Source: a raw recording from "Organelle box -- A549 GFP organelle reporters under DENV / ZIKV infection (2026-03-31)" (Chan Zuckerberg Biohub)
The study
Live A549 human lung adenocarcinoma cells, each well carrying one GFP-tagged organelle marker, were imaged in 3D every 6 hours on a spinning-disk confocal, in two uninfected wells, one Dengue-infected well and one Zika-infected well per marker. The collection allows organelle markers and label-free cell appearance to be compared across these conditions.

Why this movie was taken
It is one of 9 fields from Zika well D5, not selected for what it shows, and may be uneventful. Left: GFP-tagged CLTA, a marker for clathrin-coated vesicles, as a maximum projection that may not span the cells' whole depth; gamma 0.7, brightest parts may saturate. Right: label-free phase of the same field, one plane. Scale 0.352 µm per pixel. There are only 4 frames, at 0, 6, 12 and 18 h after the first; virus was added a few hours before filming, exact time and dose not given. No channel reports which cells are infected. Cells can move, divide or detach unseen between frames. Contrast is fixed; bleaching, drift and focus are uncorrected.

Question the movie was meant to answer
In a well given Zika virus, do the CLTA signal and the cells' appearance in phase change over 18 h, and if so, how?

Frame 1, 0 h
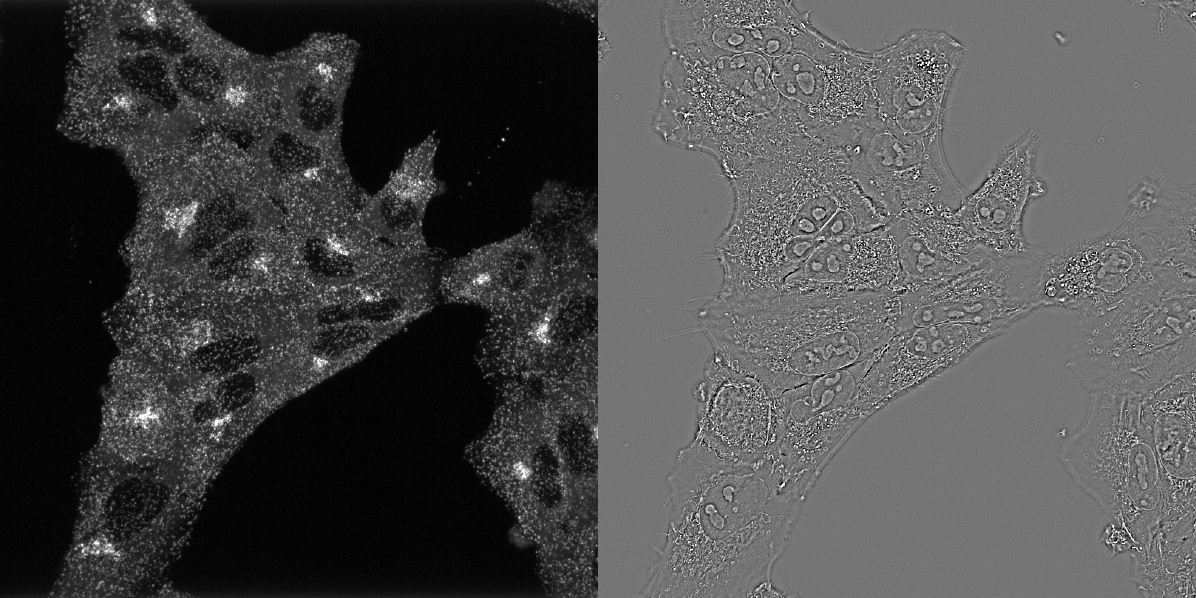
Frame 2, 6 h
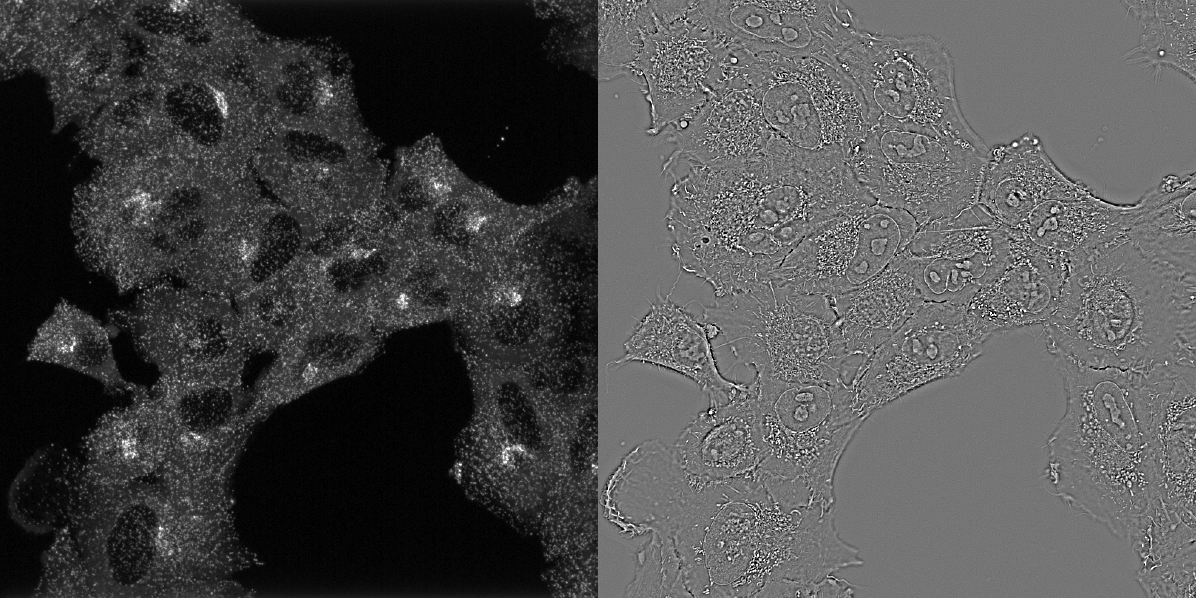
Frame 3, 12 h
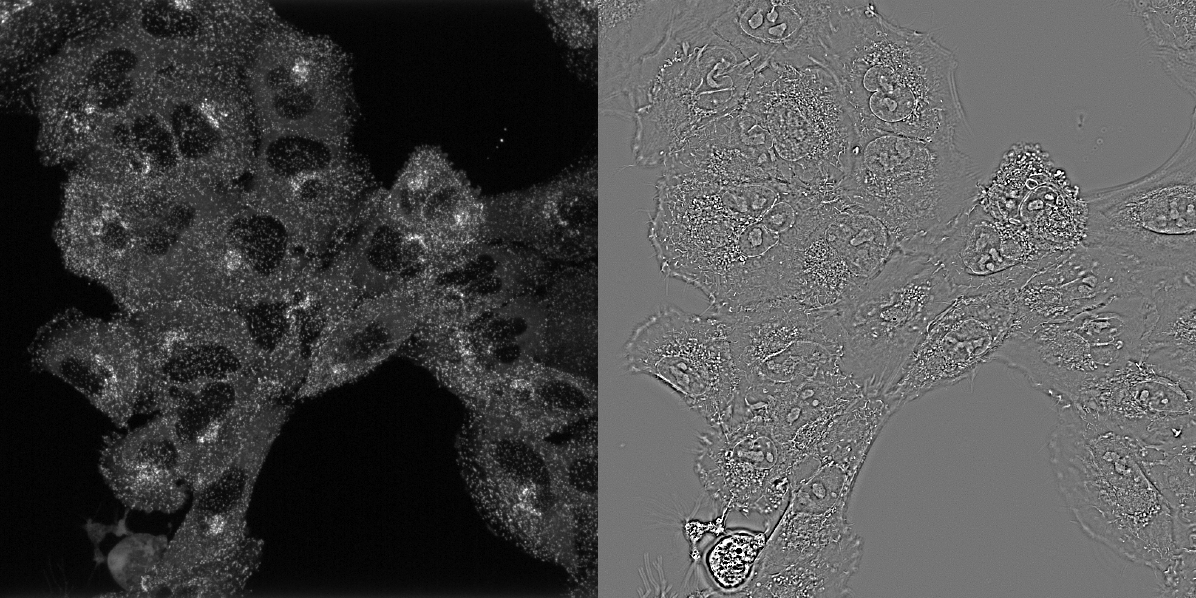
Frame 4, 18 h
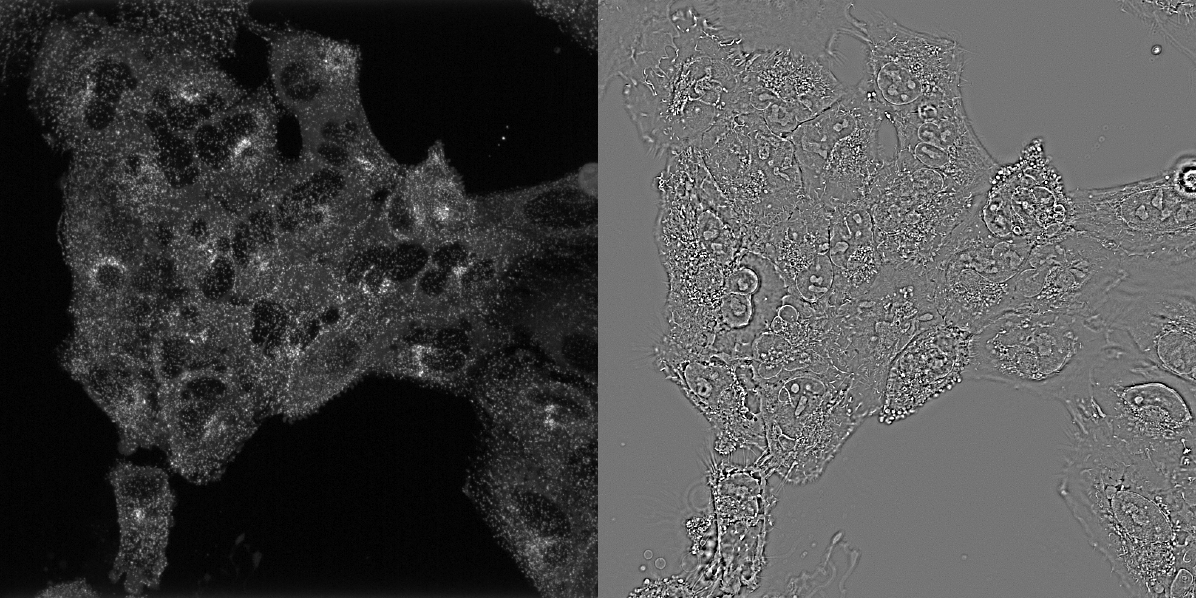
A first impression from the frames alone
The juxtanuclear clathrin pool disperses while scattered coats persist, with the largest drop before phase shows damage. Frames: at 0 h most A549 cells hold a compact CLTA patch beside the nucleus; later the patches are weaker and broken up while fine puncta keep nearly the same contrast. Earlier measurement: strongly concentrated patches cover about 1.4, 0.7, 0.5 and 0.4% of cell area at 0, 6, 12 and 18 h. Three fields of this Zika well end at about 26-36% of their starting share, against 56-83% in three uninfected fields. Knowledge: CLTA marks trans-Golgi/endosomal coats as well as plasma-membrane pits, and flaviviruses can disperse Golgi staining in other cells. Inference: the trans-Golgi/recycling compartment is loosening, or its coats are being released, while surface coats persist; halving by 6 h would make this an early response rather than a result of death. Cell flattening, crowding, a well effect or an unmatched starting state could also contribute.

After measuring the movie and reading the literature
Central clathrin cluster fades in virus-treated wells
In 3 of 3 fields from wells given Zika or dengue virus, the area of brightest clathrin signal, mostly clumps beside the nuclei, fell by more than half over 18 hours, against 0 to a third in 3 uninfected fields, but patch-by-patch measures overlap and infection as the cause was not tested.

A549 cells show two clathrin light chain populations: fine dots over the cell, and a bright cluster beside the nucleus, where trans-Golgi and recycling membranes usually sit (established knowledge; no Golgi marker here).

What the claim needs most could not be tested: which cells are infected, what the cluster is, its full-depth volume, matched cell density, and replicate wells.

What is seen: the area of strongly concentrated signal falls more in the virus wells. In the main Zika field, area above twice its surroundings goes from 3.15 to 1.47% over 18 h. It falls below half in 3 of 3 virus-well fields (0.47, 0.43, dengue 0.32) and in 0 of 3 uninfected fields (0.98, 0.79, 0.68). Dot contrast stays higher than in controls in both Zika fields (0.92, 0.95 against 0.82-0.86) but not in the dengue field (0.83).

What does not hold as first stated: per-patch measures overlap. One uninfected field (U2_0) loses as much patch height as the second Zika field, and more excess signal per patch. Patches spread in all virus fields (17-35%) but also by 17% in one uninfected field, and break-up is clear in two of three virus fields, slight in the main one. Pooled patch height excludes no difference under only one patch-number rule. Most of the main field's fall comes by 6 h, yet controls also lose bright signal then and the 6 h difference is unresolved, so "before phase shows damage" is not established, although overtly dying cells here appear only at 12-18 h.

Bleaching, focus or saturation are unlikely main causes, since mean loss is alike in all conditions. A projection that misses depth, or thickening cells, could still lower patch-to-surround ratios.

The best inference, about even odds, is flavivirus remodelling around the centrosome. Dengue nuclei at 12-18 h look moulded around a granular mass (uncounted, and some lobed nuclei occur in controls). In A549, West Nile and Zika replication vesicles gather there; Zika disperses the compact Golgi in SNB-19 cells (the nearest result); both viruses make GM130 diffuse. Dengue dsRNA partly co-localizes with the clathrin adaptor AP-1A, so coat release is possible. The main rival is a well, density or starting-state difference: there is one well per virus.

No paper accompanies the data. Golgi dispersal by these viruses is known. What would be new is a live course of the clathrin pool itself, with surface dots as internal comparison; it is a lead, not a result.

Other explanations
1) Well, growth, density or starting-state effect, about 30%. For: U2_0, which fills up, loses a third of its bright area and half its excess per patch; virus fields began fuller (0.49-0.59 of frame) than U1_1 and U2_7 (0.43, 0.40). Against: D7 at 0 h (26,076 um2) was as full as later control frames yet had strong patches; U2_0 began at a similar fill (23,847 um2) and lost less bright area; its patches shrink rather than spread. Cell number was not counted, so this stands.
2) Selective coat release from an intact TGN, about 10%. For: bright pool falls while dots stay in Zika. Against: break-up in Z3 and D7. CLTA alone cannot separate it from the lead.
3) Projection, bleaching, focus, saturation or display as main cause, about 10%. Mean loss is similar (12-22%) in all conditions and saturation (at most 0.3%, highest at 0 h) would hide part of the fall. But a maximum projection that misses depth, or cells thickening so that local cytoplasm brightens, could lower patch-to-surround ratios; not excluded.
4) Dying or rounded cells: a few at 12-18 h; contributor only, since spread cells also show faint patches.

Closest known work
Nearest: PMC13517270 (opened): in Zika-infected SNB-19 cells the compact Golgi becomes more dispersed on or in the replication compartment, and NS3 alone does similarly. Same virus and direction; differs in marker, cell line, fixed cells.
PMC8648732 (opened): GM130 diffuse/expanded in dengue- and Zika-infected BHK-21, Vero and mosquito cells, fixed 48 h. Same viruses and direction; differs in cis-Golgi marker, cells, late time.
PMC13288479 (opened): A549; West Nile and Zika replication vesicles cluster at the MTOC; no clathrin in the passages read.
PMC8699624 (opened, passages only): Golgi MTOC and centrosome closely associated with Zika viroplasm.
PMC8435300 (opened): Golgi barely visible by EM in Zika-infected glioblastoma cells, 48 h.
PMC4474434 (opened): AP-1A partly co-localizes with dengue dsRNA near the nucleus in Huh7; adaptor rather than clathrin.
PMC7564011 (opened): flavivirus egress via Lyn; no Golgi dispersal in passages read.
What is left as new: a live time course of the clathrin pool itself, with surface dots as an internal comparison. Not found in checks (titles and abstracts of open papers only).

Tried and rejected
Loose 1.5x-local and 2x-median thresholds: no separation. Peak density over 2.25x and core/total share: no consistent separation. Excess per patch, patch area over 2.2x and number of pieces: no separation; radius of gyration: U2_7 ties D7. Dark holes as a proxy for nuclei or replication bodies: noisy, no difference. Pooled per-patch height: depends on patch-number rule; 6 h not resolved. Not done: tracking single cells (6 h gaps), counting nuclei or indented nuclei, 3D volume.

